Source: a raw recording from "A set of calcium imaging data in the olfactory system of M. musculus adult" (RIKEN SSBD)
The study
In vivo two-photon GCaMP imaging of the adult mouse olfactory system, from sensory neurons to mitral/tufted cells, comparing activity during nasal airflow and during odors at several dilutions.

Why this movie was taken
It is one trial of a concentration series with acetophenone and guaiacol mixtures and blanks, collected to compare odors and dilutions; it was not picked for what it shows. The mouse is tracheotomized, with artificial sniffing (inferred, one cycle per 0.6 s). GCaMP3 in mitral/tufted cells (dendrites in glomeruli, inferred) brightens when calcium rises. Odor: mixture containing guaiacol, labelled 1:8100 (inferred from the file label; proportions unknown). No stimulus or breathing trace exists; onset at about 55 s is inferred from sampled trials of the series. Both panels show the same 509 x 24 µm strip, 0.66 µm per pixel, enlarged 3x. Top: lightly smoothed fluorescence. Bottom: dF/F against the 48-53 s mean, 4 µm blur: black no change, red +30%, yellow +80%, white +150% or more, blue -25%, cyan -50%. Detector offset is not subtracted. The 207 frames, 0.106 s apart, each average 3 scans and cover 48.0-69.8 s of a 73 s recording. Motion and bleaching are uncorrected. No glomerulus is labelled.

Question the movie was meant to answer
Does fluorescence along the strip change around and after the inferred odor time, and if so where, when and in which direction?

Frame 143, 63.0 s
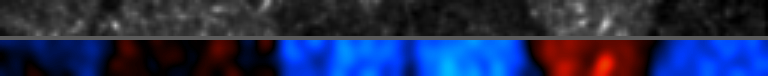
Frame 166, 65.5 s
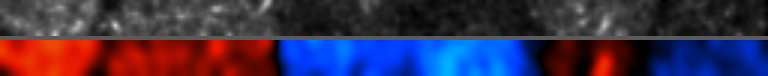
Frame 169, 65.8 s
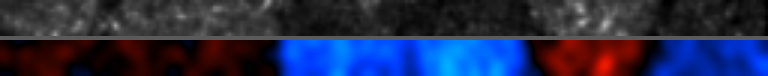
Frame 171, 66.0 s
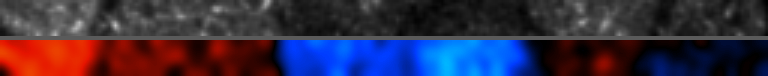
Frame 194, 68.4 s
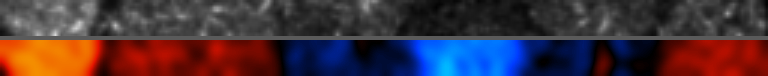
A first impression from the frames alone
One probable dendrite stays raised long after its glomerulus has returned to baseline. As the dominant region fades, one oblique elongated structure keeps a much higher signal from about 62.3 s onward. It is still above its mean at 69.8 s, when most of the region is slightly below, about 8-9 s after the inferred odor end. A second bright resting structure nearby is about as strong at 61.0 s, but lies in a stripe below its mean at 66.6 and 69.2 s. The glomerulus therefore may end with members of opposite sign, as though one cell or branch carries persistent activity or slower calcium clearance. The distance is too large for an in-plane motion pair, but a slow depth shift that brings this process into focus would look similar.

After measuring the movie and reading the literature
One branch re-brightens as its glomerulus fades
Inside one smell-processing unit of one mouse's brain, a thin branch brightened again as the rest of its unit faded after the odor apparently ended, clearly in three of four odor trials and not in one blank, as if it were active on its own schedule; why it does so was not tested.

What could not be tested comes first: there is no structural channel, stimulus trace, repeat of one condition or traced cell body, so focus drift is not strictly excluded and cell type, odor end and mechanism are inferred. All evidence comes from one structure in one mouse.

Output neurons of a glomerulus share a sensory input but need not share a time course. Here the dominant glomerulus is strongly excited and then falls sharply near 61 s. One oblique process about 400 µm along the strip does the reverse: as the glomerulus falls from +122% to +39%, it climbs to +161% at 63.6 s, then declines through two further bumps to about +27% at 69.6 s, when the glomerulus is slightly below rest. A second bright structure follows the glomerulus to -15%. The first reader's observation stands, but this is renewed brightening, which argues against slow calcium clearance alone.

The divergence is clear in 3 of 4 odor trials, appears only at the very end in the fourth (Acp300), and is absent in one blank, whose view is displaced. The process's own contrast after odor is 2.64, 2.44, 2.04 and 1.55 times rest, against 1.05 in the blank. The same footprint lights up alone before odor in 3 of 4 odor trials, which favours an independently active cell or branch over focus. Bouts are not significantly more frequent after odor (8 against 3, p 0.37), so a spontaneous bout riding on a raised level remains possible.

Against my reading: in Acp900 a bright neighbour partly co-varies (r 0.53); the blob's fitted shape becomes more compact; two other sites in the strip show as much independent variance after odor. Weaker recruitment early in odor is proportional only; the raw rise is not smaller by 57-58 s in any odor trial.

Could processing produce it? Averaging three scans and light smoothing blur over 0.1 s and a few micrometres and cannot make a seconds-long local rise. Clipping flattens peaks, but unclipped pixels repeat the result, as do difference traces. Simulated shifts add at most about 3%. A single-plane strip could confuse crossing processes: a vertical segment beside it has a different time course, so the spot is probably two overlapping processes. The excerpt ends before the process returns to rest.

The nearest paper opened, PMC6597857, already shows sister tufted cells of one glomerulus with different timing; a few mitral cells outlasting glomerular stimulation are also known. What is left is seeing seconds-long post-odor divergence on one process inside the glomerulus, across two mixtures. The source paper was not available.

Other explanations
1) Slow calcium clearance only: against, the signal rises from about +106% to +161% after the fall begins, with separate bumps. About 0.03.
2) Depth drift into focus: not excluded for lack of a structural channel. Against: reversible 1-2 s bumps with the same footprint, including 3 before odor; residuals of two bright neighbours do not consistently follow (r with the second structure -0.08, 0.21, 0.53, -0.17 after odor; third -0.01 to 0.15). For: Acp900 covariation; the fitted blob becomes more compact. About 0.1.
3) In-plane motion: simulated shifts too small. Under 0.01.
4) Saturation, offset or display scale: unclipped pixels and difference traces show the same. Under 0.02.
5) Local branch event rather than whole cell: cannot be separated in a 24 µm strip; about 0.15, overlapping with the best explanation.
6) External/superficial tufted or another labelled process crossing the glomerulus: open, about 0.25, overlapping.
7) Spontaneous bouts unrelated to the odor: rate test p 0.37 cannot reject this; raised level in 4 of 4 odor trials and not in the blank favours an odor link, about 0.65 to 0.35.

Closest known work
NEAREST OPENED: PMC6597857 (passages): two-photon imaging with artificial inhalation; sister tufted cells of one glomerulus differ in onset and duration, shown beside the glomerular trace. Left as new here: a process inside the glomerulus diverging for seconds after odor; not found in the passages read.
PMC5890244 (passages): sister M72 mitral/tufted cells give diverse excitation and inhibition; spikes, awake, first sniff.
PMC6175855 (passages): a few mitral signals outlast laser stimulation of one glomerulus while neuropil ends promptly; somata.
PMC3578271 (passages): juxtaglomerular OFF cells, 3% of responding cells; somata.
PMC8059884 (passages): some glomerular glutamate signals return slowly after offset; whole glomeruli. It cites Matsumoto 2009 (odor-induced persistent discharge of mitral cells) and Patterson 2013 (odor afterimage): nearest by title, neither read (Patterson not open; Matsumoto not found).
PMC4254087 (abstract opening only): mitral bursts asynchronous among adjacent cells; a close lead for independent bouts.

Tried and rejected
Rejected as causes: in-plane drift (12, 26), clipping (18, 32), ratio/offset (14), slow decay (26). Claims dropped or narrowed on re-check: systematic under-recruitment during odor (proportional only); significantly more bouts after odor (p 0.37); spot unique in the strip (other sites equal it by one measure). Shape: fitted major SD falls from 2.7 to about 1.0 pixel and the centroid moves about 1.6 pixels, which alone could look like focusing or a dim contaminated rest fit. Not possible here: structural marker, depth series, repeats of one condition, stimulus trace, tracing to a soma.

